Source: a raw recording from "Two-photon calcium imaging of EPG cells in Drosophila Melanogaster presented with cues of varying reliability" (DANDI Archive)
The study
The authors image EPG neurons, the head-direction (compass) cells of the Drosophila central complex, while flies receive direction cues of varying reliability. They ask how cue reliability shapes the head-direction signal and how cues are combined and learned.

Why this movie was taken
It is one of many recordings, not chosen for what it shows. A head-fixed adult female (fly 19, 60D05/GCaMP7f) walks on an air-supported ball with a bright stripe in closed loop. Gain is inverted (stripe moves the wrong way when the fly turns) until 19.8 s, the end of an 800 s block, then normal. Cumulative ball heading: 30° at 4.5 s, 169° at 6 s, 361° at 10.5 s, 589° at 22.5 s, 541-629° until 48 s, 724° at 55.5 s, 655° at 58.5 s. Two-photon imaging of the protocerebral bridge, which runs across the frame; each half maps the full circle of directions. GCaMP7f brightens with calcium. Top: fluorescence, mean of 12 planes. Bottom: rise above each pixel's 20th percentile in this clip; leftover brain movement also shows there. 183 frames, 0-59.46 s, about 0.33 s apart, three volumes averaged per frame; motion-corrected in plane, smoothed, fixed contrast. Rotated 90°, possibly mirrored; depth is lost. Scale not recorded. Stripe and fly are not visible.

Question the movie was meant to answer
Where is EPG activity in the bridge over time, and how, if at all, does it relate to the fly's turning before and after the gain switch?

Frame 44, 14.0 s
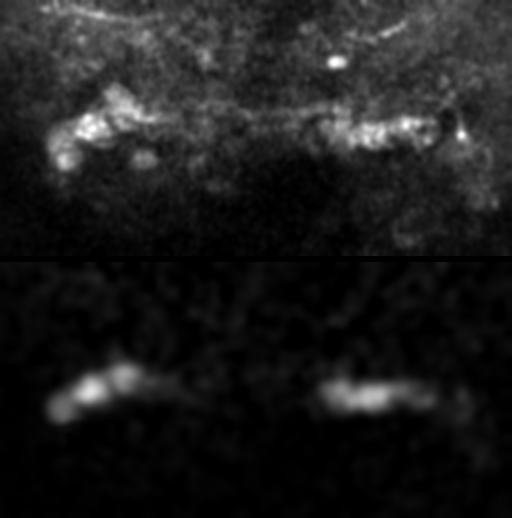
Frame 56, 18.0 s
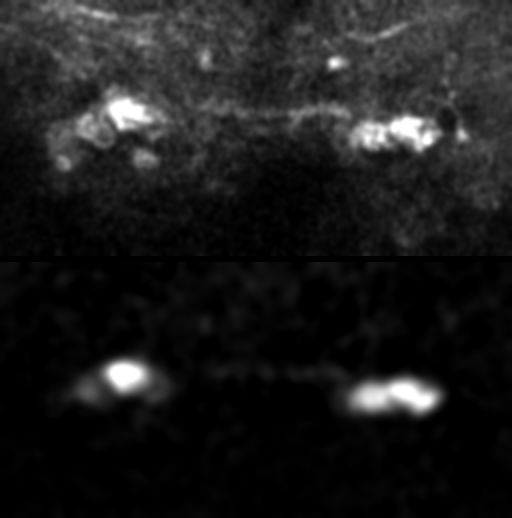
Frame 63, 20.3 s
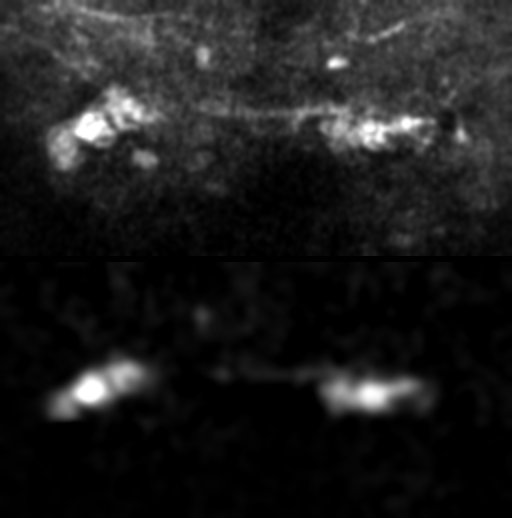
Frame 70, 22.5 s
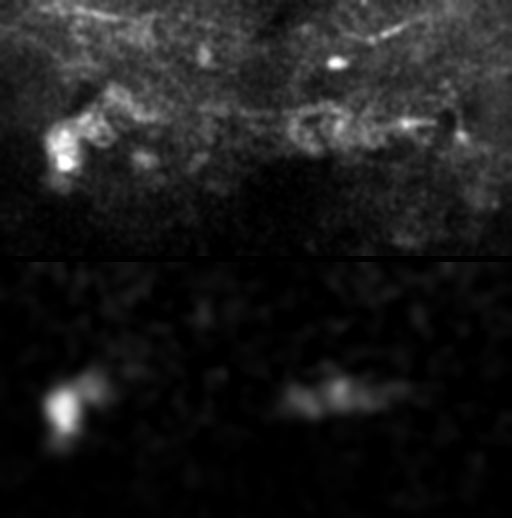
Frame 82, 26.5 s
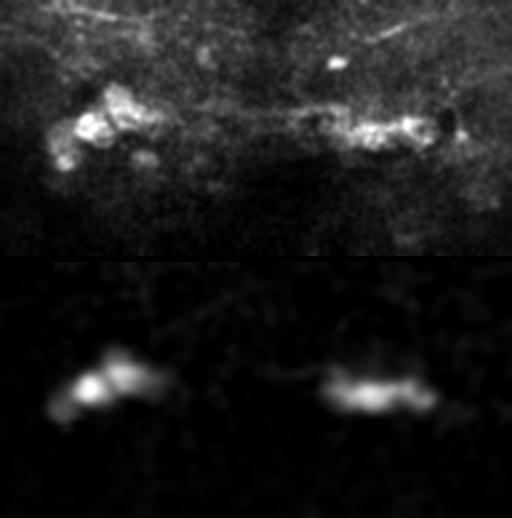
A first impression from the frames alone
The bump takes on its normal-gain relation to turning more than a second before the recorded switch. Seen: from about 18.6 s EPGs behind the bump brighten in both halves, and the bump has slipped back about 40° by 19.3 s, while ball heading rises 23° net between 18 and 19.5 s. Rising heading with a backward bump is the pairing found after the 19.8 s switch, not before it. Inference: the imaging and behaviour clocks may be offset by a second or so, a counter-turn may fall between ball readings, or the bump may relax after the fast turn. A clock offset would move the flip and make it immediate, so this affects the main conclusion.

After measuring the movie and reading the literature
Compass reversal comes before the marked gain switch
In one fly the compass signal reverses its relation to turning about 1.8 seconds before the marked switch, and a second fly gives partial support, so the marked time may be late, although the stripe's own record was not available to prove it.

The decisive test could not be run: the stripe trace and full-rate ball yaw are not in these files. What follows is what the pixels and 1.5 s heading readings allow.

In this fly the compass bump follows the stripe. In inverted gain, rising heading carries the bump one way along the bridge; afterwards it carries it the other way. The normal-gain stretches of 6 of 6 movies share the later sign, so that is the ordinary relation.

The first reader's observation is real. Both bump copies advance at 17.6 s, peak at 18.3 s, and slip back 47 deg by 19.3 s, while heading rises 23 deg between 18 and 19.5 s. Calcium is exchanged between neighbouring glomeruli in both halves. Drift, splices and duplicated frames are ruled out. The clip averages three volumes and all planes; that blurs timing by about 0.3 s and cannot produce a matching slip in both halves lasting a second. The coarse heading excerpt is the weaker link: a counter-turn between readings would be invisible.

A model with one reversal places it at 17.85 s in this movie, under 162 settings and in 99.8% of bootstraps before 19.5 s. Movie 917, switching the other way, shows the same kind of mismatch in the same interval: heading +52 deg, bump +71. Across 51 other intervals with turns of 20 deg or more, none had a wrong-way move that large. But 917 loses its lock soon after, and with a longer window its fit hardly separates 18.0 from 19.8 s. A least-squares fit put this movie at 19.0-19.4 s. Movie 916 fits 16.7 s, 915 is broad, and 906 and 920 are uninformative. Firm timing therefore comes from 1 of 6 movies, with partial support from 1 more.

The best explanation, at about 60%, is that the 19.8 s mark is late. It equals 200.0 and 1000.2 s counted from the first volume, the nominal protocol times; a stripe program started about 1.8 s before imaging would shift both switches alike. That mechanism is inferred. A clock offset between imaging and ball is disfavoured, since they agree within 0.25 s in well-locked stretches of two movies. A hidden counter-turn, relaxation after a fast turn, or a stripe reset remain open.

The nearest paper opened, the source paper, already describes flies whose bump follows the stripe under inverted gain. What is left is a possible timing error, of technical interest: it would make the reversal prompt. The stripe trace near 198 and 998 s would decide.

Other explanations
1. Hidden counter-turn within the single 18-19.5 s reading interval, stripe still inverted: possible in main; 917 would then be chance or early loss of locking. About 17%.
2. Bump relaxing after the fast turn: after the nine other forward-jump frames in the inverted stretch (5.6-13.4 s) there was no net backward move over 1.3 s, but heading was often still rising then, so the test is weak. It would not explain 917, then in normal gain. About 10%.
3. Stripe reset or jump at the block change: untested, stripe not visible. About 7%.
4. Imaging and ball clocks offset by a second or more (the first reader's form): disfavoured by lag of 0 +/- 0.25 s in locked stretches of main and 916; lag estimates in 915, 906 and pre-switch 917 are erratic, so this is shown for 2 movies only. About 3%.
5. Brief real swap from stripe to self-motion control in the brain: about 3%. Anticipation of an unsignalled switch: below 1%.

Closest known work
PMC12321575 (opened): nearest; same dataset and protocol, reports flies whose bump follows the stripe in inverted gain. The sign flip itself is thus known. What is left is only a possible 1.8 s error in the marked switch time, a technical point.
PMC9286743 (opened, passages): model learns a reversed gain, slowly; different from the fast flip here.
PMC11365315 (opened, passages): ring-attractor model with low, normal and high gain; nothing on switch timing.
PMC5440168 (search result only): angular velocity integration in the fly compass; background.

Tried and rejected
Background brightness as a sign of panel restart: nothing common near 18 or 19.8 s. Least-squares switch fit: main 19.0-19.4 s, 917 16.5 s; I then used a capped absolute-error fit, a choice made after seeing the first result. Placebo flips in stretches without a switch: a best flip halved the no-flip misfit in 0 of 56 overlapping windows in five movies but in 3 of 19 in 920; the real stretches give 0.22 (main), 0.49 (917 to 21 s) and 0.63 (917 to 24 s). This tests that a flip exists, not its time. Timing from 906, 916 and 920: not usable.

